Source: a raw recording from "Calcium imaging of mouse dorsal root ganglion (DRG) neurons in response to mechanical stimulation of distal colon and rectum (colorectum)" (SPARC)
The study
The authors image dorsal root ganglia (DRG) ex vivo, still connected to the colorectum, to characterise how colorectal afferents respond to mechanical and chemical stimuli and where they lie in thoracolumbar and lumbosacral ganglia.

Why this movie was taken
It is one of many recordings across ganglia, mice and stimuli, not chosen for its content. It shows the L1 DRG of mouse 20200322 (male, 18 weeks, zymosan group). The file name suggests graded colorectal distension (15 to 60 mmHg), but this is not certain; onset times are not recorded. VGLUT2 sensory neurons express GCaMP6f (brighter when calcium rises); only a small share of a ganglion's neurons serve the colon. Top: widefield fluorescence, reduced in size. Bottom: the same field aligned, each spot's rise over baseline relative to its surroundings (black none, white 4%), lightly smoothed. It hides field-wide changes, and movement, focus shifts or debris can light it up; rings or crescents are probably dust. 175 frames, one in 12 kept, cover about 35 s (timing inferred from this mouse's other recordings), so brief events can be missed. Scale unknown.

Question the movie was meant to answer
Does calcium change in any neurons of this ganglion during the recording, and if so where and when?

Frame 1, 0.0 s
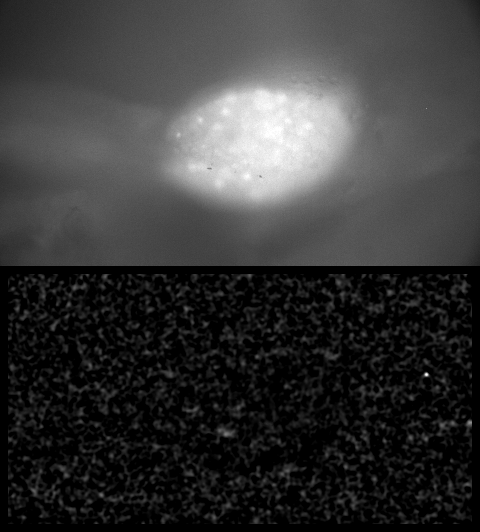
This L1 dorsal root ganglion holds the cell bodies of pseudounipolar sensory neurons, each with one axon branch toward the periphery and one toward the spinal cord. From other work, colonic afferents reach thoracolumbar ganglia such as L1 through the lumbar splanchnic nerves. Stretch of the gut wall opens mechanosensitive channels in their endings. The resulting spikes travel up the axon and can invade the soma, where voltage-gated channels admit calcium and GCaMP6f brightens within a fraction of a second, then fades more slowly as calcium is cleared. If distension is applied, it tests which of these few neurons respond. In other studies, intracolonic zymosan sensitises such afferents, so thresholds here could be lowered.

For now the ganglion looks largely at rest. Its packed VGLUT2 neurons glow together, and the brighter somata probably differ in GCaMP level, depth or resting calcium, since most show no matching rise over baseline. One weak patch, in the lower part of the ganglion between two dark specks, stands slightly above the noise. It could be a neuron with mildly raised calcium, or a small shift of tissue or debris; only its time course can tell. The sharp point outside the ganglion is probably a camera defect, not a cell.

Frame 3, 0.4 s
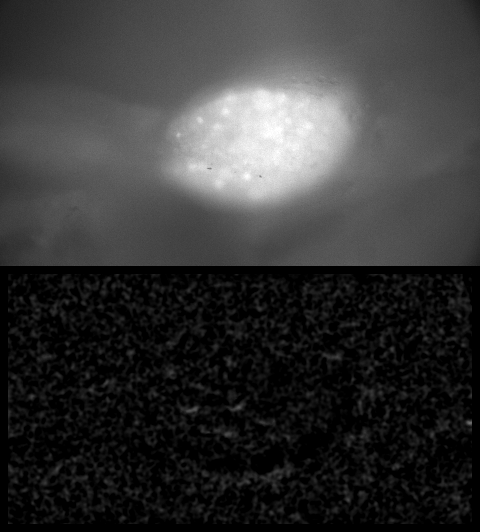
No neuron in the ganglion begins a calcium response in this interval, but one may be finishing a response. The weak patch between the two dark specks loses about a third of its signal over 0.4 s and still stands above its surroundings. If it is a small soma, it is clearing calcium after a burst of firing that began before the recording, as pumps and exchangers remove the ion and GCaMP6f releases it. The ganglion does not measurably move in these frames, so a tissue shift explains the fade less well than clearance does. Drifting debris remains possible until the patch is seen to rise.

Two thin arcs in the left and middle of the ganglion keep about the same faint strength. A loaded soma should brighten as a filled, rounded patch, so these are more likely dust or displaced cell edges. The remaining VGLUT2 neurons hold their resting glow, giving no sign of a distension-driven volley so far. The sharp point outside the ganglion has vanished, so it was probably a momentary detector event rather than a fixed camera defect.

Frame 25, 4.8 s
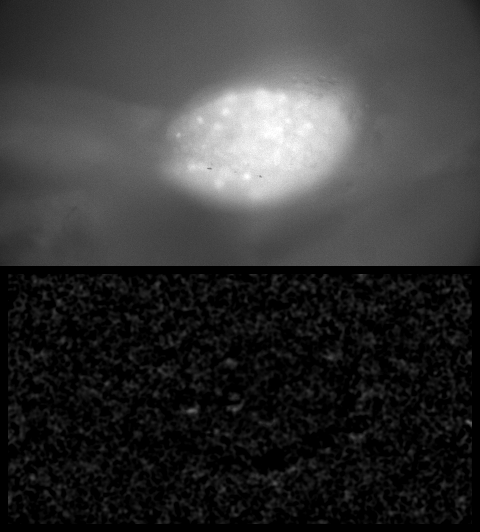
Most VGLUT2 neurons of this ganglion stay near resting calcium for these four seconds, but the patch between the dark specks makes one brief return. After sinking into the noise by about 1.2 s, it jumps up at 3.6 s and fades again by about 4.4 s, in the same place. A sudden rise followed by a slower fall is what a few spikes and then calcium clearance would produce. The ganglion moves no measurable amount at that moment, so a small neuron firing on its own is becoming more plausible than a tissue shift. The signal is still small, and debris is not excluded.

The two arcs in the left and middle of the ganglion persist, weakening and recovering slightly without spreading into filled somata. They mark no neuron that is loading with calcium. A faint patch near the ganglion's upper edge is now just visible, but is too weak to call a response.

This near-quiet could mean that no stimulus has begun, that pressure is below threshold, or that the few colonic neurons lie too deep; sparse spikes could also go undetected here.

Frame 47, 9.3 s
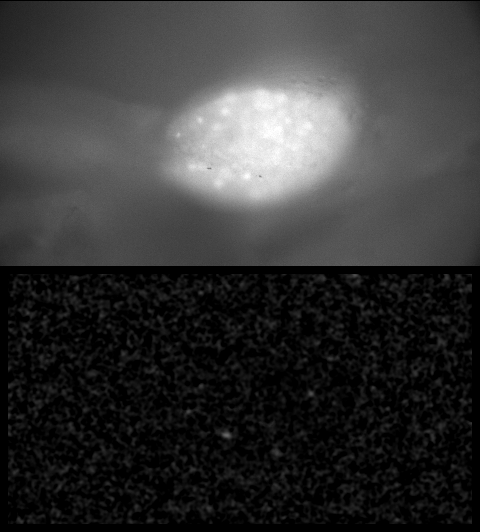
One neuron near the ganglion's lower margin, just beyond the right-hand dark speck, fires a burst, the clearest response so far. Its calcium begins to rise at 6.0 s, fills a compact, rounded soma by 6.2 s and peaks at 6.4 to 6.6 s, about 3% above its surroundings. It falls by half around 7.5 s and reaches the noise by 8.6 s, with a small bump at 9.1 to 9.3 s. That fast rise and slower fall suit spikes opening somatic calcium channels, followed by clearance.

The ganglion shifts at the same moment, by only about a tenth of this soma's width, and then holds its new position to the end of this interval. The neuron's calcium decays while the shift persists, and no neighbouring bright soma lights up, so movement cannot produce this transient. A pull arriving as the cell fires would fit the start of a distension step, and the decay would fit adapting firing, but pressure is not recorded.

The patch between the specks behaves like a second, smaller neuron. It jumps up at 5.8, near 7.0 and at 9.1 s, each time fading over about half a second or more. The first jump slightly precedes the shift and the last comes during the hold, so these brief bursts are not simply locked to movement.

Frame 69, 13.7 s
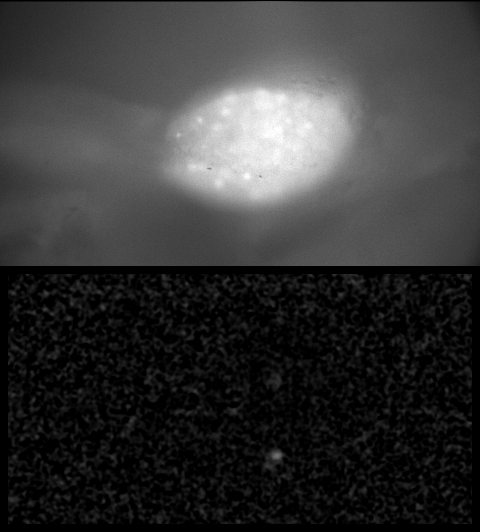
The neuron near the lower margin fires again as the ganglion is shifted a second time. The first shift ended at 10.3 to 10.5 s, after about 4.5 s. A new one begins at 12.1 to 12.3 s, and this soma starts to load with calcium within the same few tenths of a second. It fills as a rounded patch by 12.9 s and is still bright at 13.7 s, though at about half the strength of the first response.

Two responses beginning with two shifts about six seconds apart suggest one mechanical event behind both. In earlier work with this kind of preparation, the colorectum was distended in pressure steps of 5 s (PMC6513768), so a distension step pulling on the attached tissue is a good candidate. The spot is darker than its surroundings from about 9.9 to 11.9 s, between the shifts. Its average over the recording probably includes raised calcium, so rest looks dark.

The small neuron between the specks gives its strongest burst, jumping at 9.9 s and clearing by about 11.5 s, while the ganglion returns to rest; the second shift does not excite it. A faint, broad patch in the upper-middle ganglion emerges slowly between 10.7 and 12 s, while the tissue is still. It could be a deeper neuron, but is too weak and gradual to call. Most VGLUT2 neurons stay quiet.

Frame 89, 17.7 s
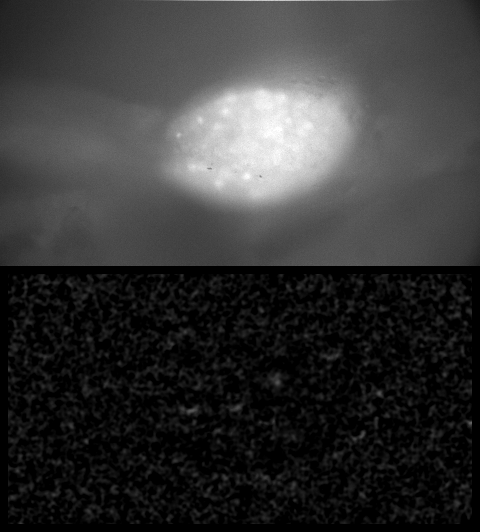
The neuron near the lower margin fires less steadily and falls silent as the second shift ends. Its soma drops to about a quarter of its signal by 14.1 s, refills at 14.5 to 14.7 s, is in the noise by 15.3 s, and gives a last small rise at 16.3 to 16.5 s. The ganglion stays displaced, by about a quarter of a soma's width, until 16.5 s and is back at rest by about 17.1 s. Calcium therefore comes in short packets that weaken during a held shift, as expected if firing adapts and becomes intermittent. The steady shift does not by itself reproduce these ups and downs.

A fainter, broader patch appears beside the compact soma, on its marginward side, from 13.5 to about 16 s. It could be a second, deeper neuron, scattered light, or tissue brightening with the shift.

The upper-middle patch stays faint and strengthens slightly by 17.7 s, after the tissue has returned. It has no sharp onset, so it could be a deeper neuron with slowly rising calcium or a slow focus change. The arcs lie on one side while the ganglion is displaced and on the other once it is back at rest, so they report position, not firing. Most VGLUT2 neurons show no response.

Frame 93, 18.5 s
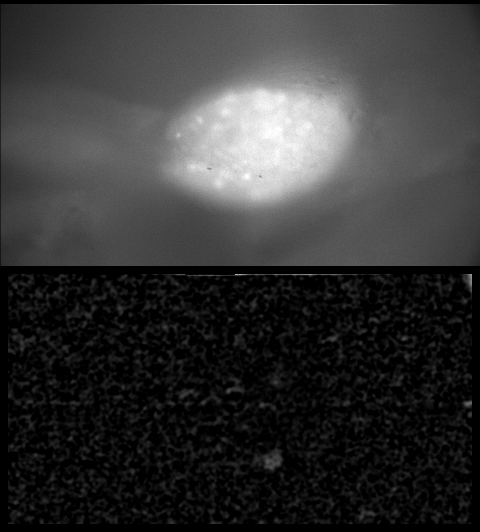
The ganglion is shifted a third time, more strongly, and cells near the lower margin begin to gain signal. It moves by nearly half a soma's width between 18.3 and 18.5 s, about twice the previous shift. A graded series of pulls, with onsets near 6, 12.2 and 18.4 s, is what stepped colorectal distension would be expected to give, so the six-second rhythm more likely belongs to the stimulus than to the neuron. Pressure itself is not recorded.

The first light is not centred on the neuron that fired before. It is a broader, fainter patch on that cell's marginward side, already detectable at 18.3 s, while the compact soma is only starting to rise at 18.5 s. A second, deeper neuron beside it may be loading with calcium first. Part of the gain at 18.5 s could also come from the displaced ganglion edge, so it is not yet a clear response.

Over the same steps the left and middle arcs fade on one side and reappear on the other, as they should when the tissue moves. The upper-middle patch dims, which fits a focus change at least as well as a neuron clearing calcium. No other neuron clearly responds.

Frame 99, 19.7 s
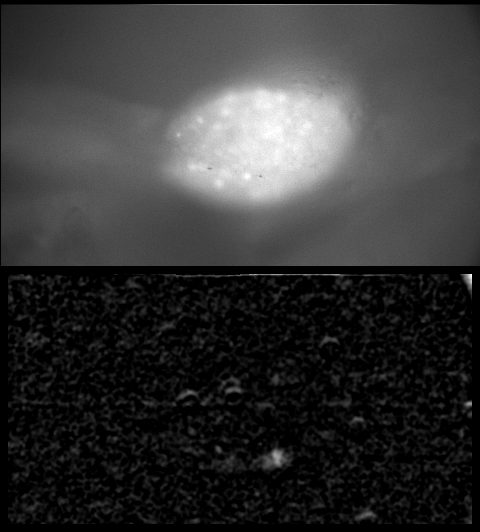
The neuron near the lower margin fires a third burst, about as strong as its first. Its compact soma climbs from 18.5 s to a peak near 19.3 s, roughly 3% above its surroundings, then softens slightly by 19.7 s, as if spikes are admitting calcium about as fast as it is cleared. The ganglion is already at its new position by 18.5 s and stays there while the soma brightens further, so movement does not explain this rise.

The broader patch on its marginward side reaches its level by 18.7 s, ahead of the compact soma, and then stays flat. The two therefore follow different time courses, which argues for two sources, perhaps the neuron and a deeper neighbour. The patch's plateau matches the held shift, however, so brightening of the displaced margin could contribute.

The small spot and faint haze toward the other dark speck appear with the arcs, so I would not call them responses. Most VGLUT2 neurons remain quiet. The burst begins within a few tenths of a second of the shift, which fits an afferent excited by a distension step, although no pressure trace confirms it.

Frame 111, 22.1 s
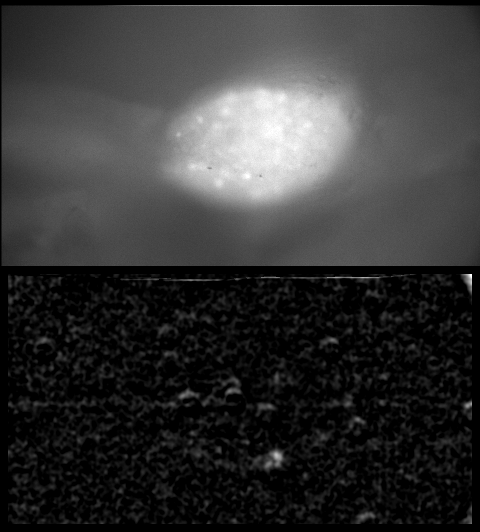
The neuron near the lower margin keeps firing through this interval, but in volleys rather than at an even rate. Its compact soma peaks at 20.5 s and again at 21.1 to 21.3 s, about 3% above its surroundings, falls to about half of that at 21.7 s and rebounds by 22.1 s. The ganglion's shift holds through the dip, and the broader patch beside the soma stays flat, so neither movement nor focus readily explains it. More likely spikes pause, calcium is partly cleared, and a new volley refills the cell. Continued firing during a maintained shift differs from the first response, which had decayed within about two seconds; a stronger pull may sustain the discharge longer.

The patch looks two-lobed when the compact soma dims, with the second lobe on its marginward side. That favours a second, deeper neuron beside it, though its flat course could also come from the displaced margin.

The arcs keep the same orientation inside and outside the ganglion, as optical dust does when the tissue moves beneath it; they say nothing about firing. The haze toward the other dark speck fades while the arcs persist, so it is not tied tightly to them. No other neuron clearly responds.

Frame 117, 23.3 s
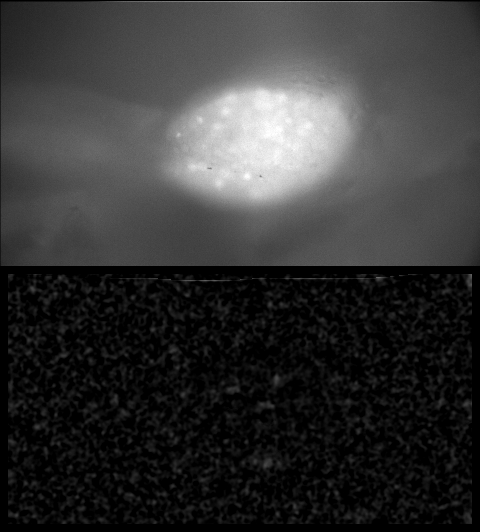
The neuron near the lower margin stops firing and its soma clears calcium, ending a burst of roughly four seconds. Its compact core falls steeply from 22.3 to 22.7 s and leaves a broader, dimmer patch on its marginward side. The ganglion stays fully displaced until 23.1 s, so the core's fall comes before the tissue relaxes. If a distension step is holding the shift, the afferent has adapted to it before it ends.

The remaining patch behaves differently. It barely changes while the core collapses, then drops by about half between 22.7 and 23.5 s as the ganglion springs back toward rest. Part of that drop is therefore displacement and should not be read as calcium removal. What is left is still above the noise and could be a deeper neighbour or light from the same region.

The shift lasted nearly five seconds, close to the 5 s distension steps used in earlier work with this kind of preparation (PMC6513768). That makes a pressure step the best explanation for both the pull and the burst, although pressure is not recorded. No other neuron clearly responds.

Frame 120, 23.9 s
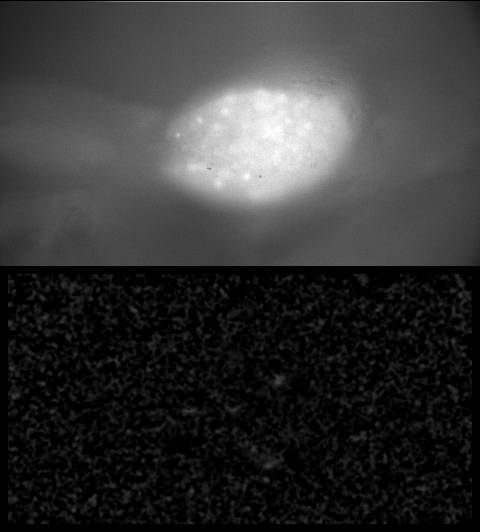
The neuron near the lower margin does not start a new burst, and its soma stays close to resting calcium. The faint haze on its marginward side lingers through 23.5 and 23.7 s, when the arcs are nearly absent, and is slightly broader at 23.9 s. It therefore does not simply go with tissue displacement: part of it could be calcium in a deeper neighbour, though it remains faint.

A small rounded patch in the upper-middle ganglion holds its place and strength from 23.3 to 23.9 s, also while the arcs are missing. It has been present since about 12 s, through displaced and resting positions alike, so displacement alone does not explain it. It could be a second neuron with slowly raised calcium, or a slow change of focus, but it shows no sharp onset and is too weak to call a response.

Short arcs reappear at 23.9 s on the side they occupy when the ganglion is at rest, so the tissue is completing its return rather than being pulled again. The other VGLUT2 neurons stay quiet.

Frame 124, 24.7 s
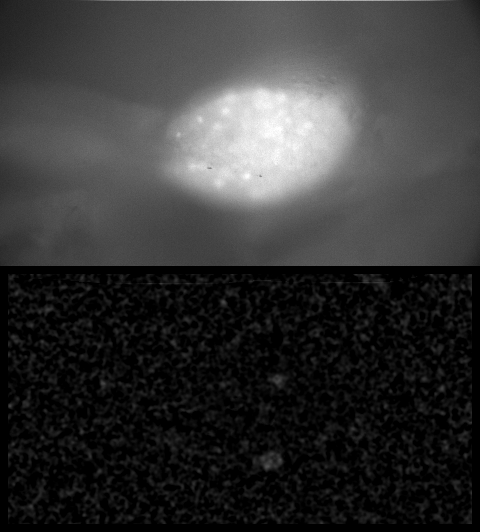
A second neuron near the lower margin may be gaining calcium while the first stays quiet. The diffuse haze at 23.9 to 24.1 s becomes a rounded patch by 24.3 s and is slightly clearer at 24.7 s. It is broader than the neuron that fired before and is centred to its marginward side, about half a soma's width or more away. The earlier neuron's own compact spot is only weakly raised, so this is probably not its fourth burst.

The ganglion is almost at its resting position through these frames, and the arcs fade as the patch settles, so displacement explains it poorly. Defocused light from the first neuron would also look broad, but nearby bright somata are about as sharp as when that neuron appeared compact. A deeper, out-of-focus neighbour with modestly raised calcium fits best, though the signal is weak and lacks a sharp onset.

The upper-middle patch holds steady while the arcs come and go, so displacement alone explains it less well, but it has no onset here. No other neuron clearly responds.

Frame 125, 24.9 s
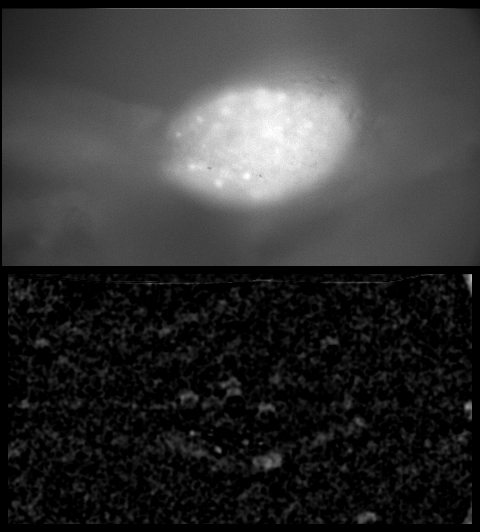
The ganglion is pulled a fourth time, abruptly and farthest of all, by nearly one soma's width within about 0.2 s. Crescents with the same orientation appear both inside the ganglion and in tissue without somata. Three already bright somata near the dark specks also light up as small points. They look sharper while somata along the upper left blur, so the ganglion has probably tilted or changed depth rather than recruited new neurons.

The region of the neuron near the lower margin becomes brighter and broader, but most of the gain is in the patch on its marginward side and arrives with the jump. It could include calcium entry, yet cannot be separated from refocusing and the brightened margin. The upper-middle patch dims only slightly.

The jump comes about six seconds after the shift at 18.5 s. Four pulls at this spacing, each larger than the last, match what four rising distension steps would do; earlier work with this kind of preparation used 15, 30, 45 and 60 mmHg for 5 s each (PMC6513768). That is an inference from movement, since pressure is not recorded. Whether this largest pull excites the neuron is not yet clear.

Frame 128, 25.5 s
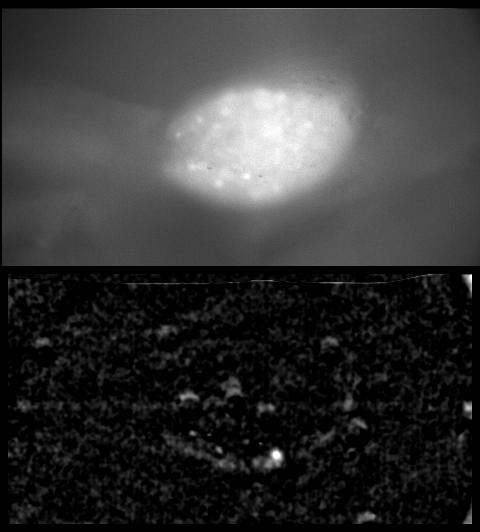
The neuron near the lower margin now fires its strongest burst so far. At 25.1 s its compact soma begins to brighten at one edge of the broad patch. It stands out sharply by 25.3 s and brightens further by 25.5 s, at or near the top of the 4% scale, as if a burst of spikes keeps calcium entry ahead of clearance. Meanwhile the ganglion's displacement, the crescents, the lower rim and the three small bright somata hold nearly steady, so displacement does not readily explain this rise.

The broad patch beside it changes little. The gain at 24.9 s was therefore probably mostly displacement, although a weakly active neighbour remains possible.

Movement leads and calcium follows within a few tenths of a second, as around 18.5 to 19.3 s. This cell has now responded at each of the four pulls, with its largest signal at the largest pull. That fits a mechanosensitive afferent driven by stepped distension, probably one with a low threshold, since it already fired at the smallest pull. Traction on the nerve or ganglion could excite it too, and no pressure record separates these. No other neuron clearly responds.

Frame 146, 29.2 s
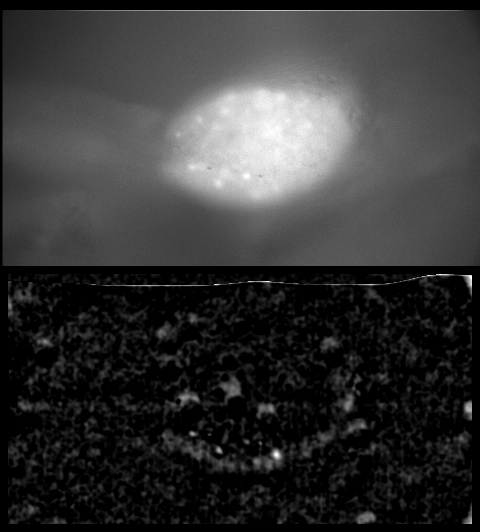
The neuron near the lower margin fires strongly for about three seconds and then slows, so its soma clears calcium faster than new spikes admit it. Its signal stays near the top of the scale until about 27.6 s, where modest changes could be hidden, eases slightly to 28.4 s, then drops sharply by 28.8 s. A partial rebound at 29.0 to 29.2 s leaves a smaller but distinct core, as a further volley would. The ganglion meanwhile stays displaced, even creeping slightly farther, so this cell fades while the pull persists. That strengthens the case for a real calcium signal and suits an afferent adapting to a sustained distension step.

The sharp drop resembles the one at 22.3 to 22.7 s, which also came before the tissue relaxed. Both could be pauses in firing followed by clearance, although a small focus change may add to them.

The patch beside it remains part of the brightened rim, consistent with the displaced margin or a weakly active neighbour. The upper-middle patch fades gradually from about 26 s and is nearly gone by 28.8 s, while the crescents persist, so it does not follow displacement. No other neuron clearly responds.

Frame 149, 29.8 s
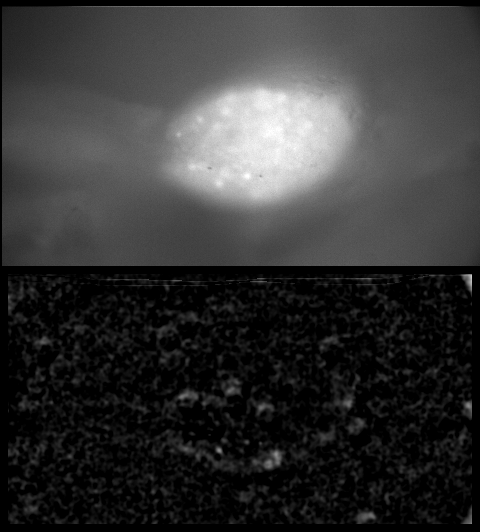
The neuron near the lower margin is clearing calcium as its firing fades, but it still holds some. Its compact core dims from 29.2 to 29.6 s while the ganglion is still fully displaced, so the fall begins before the tissue relaxes. The core is not lost: at 29.8 s it remains as one of two lobes, at little more than half its strength at 29.2 s.

The ganglion then starts returning toward its resting position. By 29.8 s it has recovered more than a third of its displacement, and the rim, crescents and small bright somata have all weakened together. The pull has lasted nearly five seconds, again close to a 5 s distension step.

The second lobe lies on the neuron's marginward side and outlasts most of the rim. A weakly active, deeper neighbour would explain it, though margin still displaced may contribute. As at 22.3 to 23.5 s, the compact soma fades while the pull still holds, and the broader patch falls later, with the release. The upper-middle patch stays near the noise. No other neuron clearly responds.

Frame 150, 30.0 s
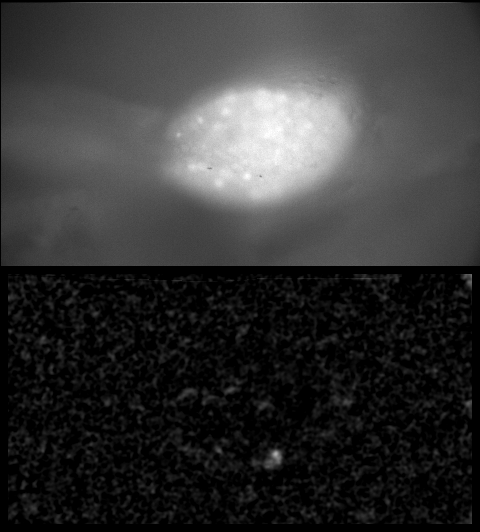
The neuron near the lower margin still holds raised calcium as the pull is released. Within 0.2 s the lobe at its soma becomes a compact, brighter point, while the marginward lobe dims into a softer shoulder. Meanwhile the lower rim nearly disappears and the crescents and small bright somata keep fading, as the ganglion gives up most of its remaining displacement. Leftover displacement should fade with them, so it explains the compact point poorly.

Two readings remain. The soma may be coming back into focus with calcium left from the last burst, which would make part of its dimming at 29.4 to 29.8 s optical. Alternatively, the release itself may trigger a few new spikes that admit calcium, in this cell or in a close neighbour. One small step cannot decide. No other neuron clearly responds.

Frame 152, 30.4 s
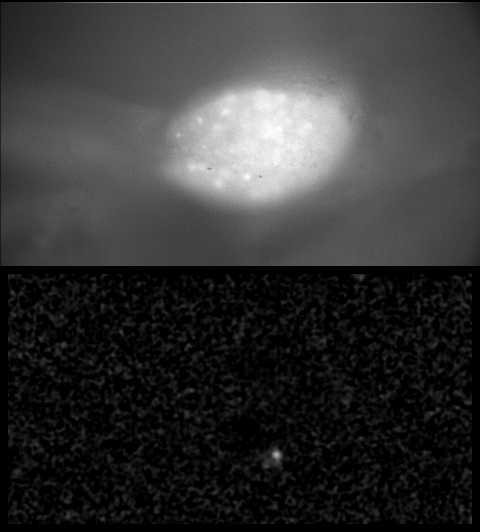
The neuron near the lower margin still holds raised calcium now that the ganglion has nearly settled back. Its compact core brightens to 30.2 s and has softened by 30.4 s, while the crescents fade into the noise. The tissue keeps only a small residual shift, about a quarter of a soma's width, so displaced bright tissue explains the core poorly. This is some of the cleaner evidence that the cell's calcium really rises.

The core does not keep climbing as it did at 25.1 to 25.5 s, so a strong new burst is unlikely. More probably, calcium left from the last burst is being seen in better focus again; a few fresh spikes at the release of the pull remain possible.

The softer shoulder on the marginward side weakens along with the crescents, so much of its strength during the pull came from displacement. What remains is faint and could be a weakly active neighbour or scattered light from this soma. No other neuron clearly responds.

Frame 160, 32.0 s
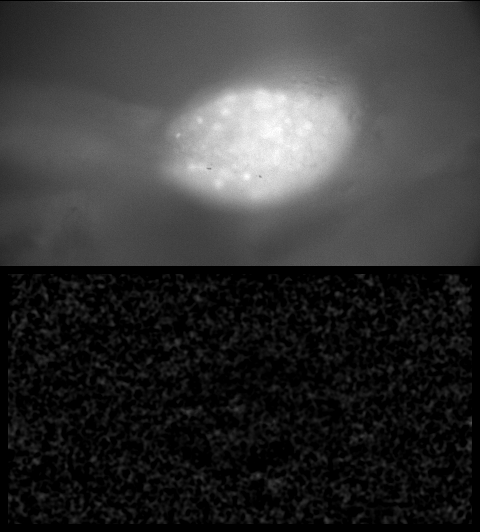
The neuron near the lower margin has stopped firing, and its soma returns to rest after the pull. The compact core softens by 30.6 s and is gone by 31.0 s, about 1.3 s after the ganglion began to relax. The tissue holds an almost constant position from 30.6 s, so pumps and exchangers clearing calcium, with no new spikes replacing it, explain this fall better than movement. For a moment at 30.8 s a dim, broader patch remains, centred to the marginward side, as in the interval before the fourth pull; a deeper neighbour may clear a little later.

By 31.8 to 32.0 s the spot is darker than its surroundings, as between its earlier bursts. A frequently active cell does this when its baseline includes raised calcium. Faint traces return in the middle of the ganglion, but no new pull is visible: the ganglion keeps a small residual shift and has not jumped again, although more than six seconds have passed since the jump at 24.9 s. The neuron stays quiet without it, which supports the link between pull and firing. No other neuron clearly responds.

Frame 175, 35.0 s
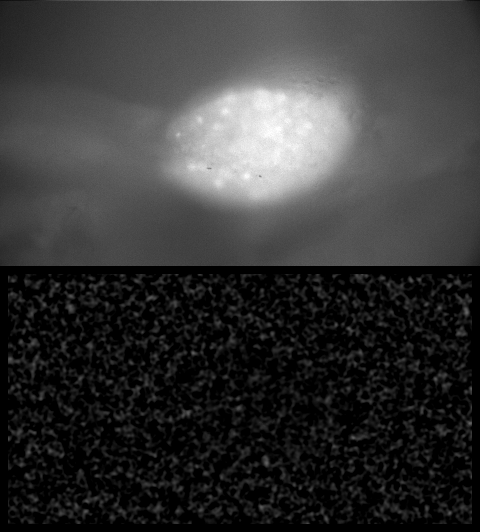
The neuron near the lower margin gives no fifth burst, and no fifth pull arrives. The ganglion only relaxes its last small residual shift by about 34 s. A faint, broad patch appears from 32.6 s, is clearest at 33.4 to 33.6 s and sinks back toward the noise by 34.8 s, but it is centred on the neuron's marginward side, where the doubtful deeper neighbour lies. A few spikes in that neighbour would look like this; a small focus change could too. The compact speck left there at 35.0 s is no stronger than the grain, which is coarser in this last frame.

Over the whole recording, two cells give sharp-onset signals. The neuron near the lower margin rises at each of four graded pulls, near 6, 12, 18 and 25 s, and most strongly at the last. That fits a mechanosensitive afferent driven by stepped distension, although pressure is not recorded. The small cell between the dark specks fires brief, irregular bursts in the first eleven seconds, not locked to the pulls. The other VGLUT2 neurons show no convincing response.

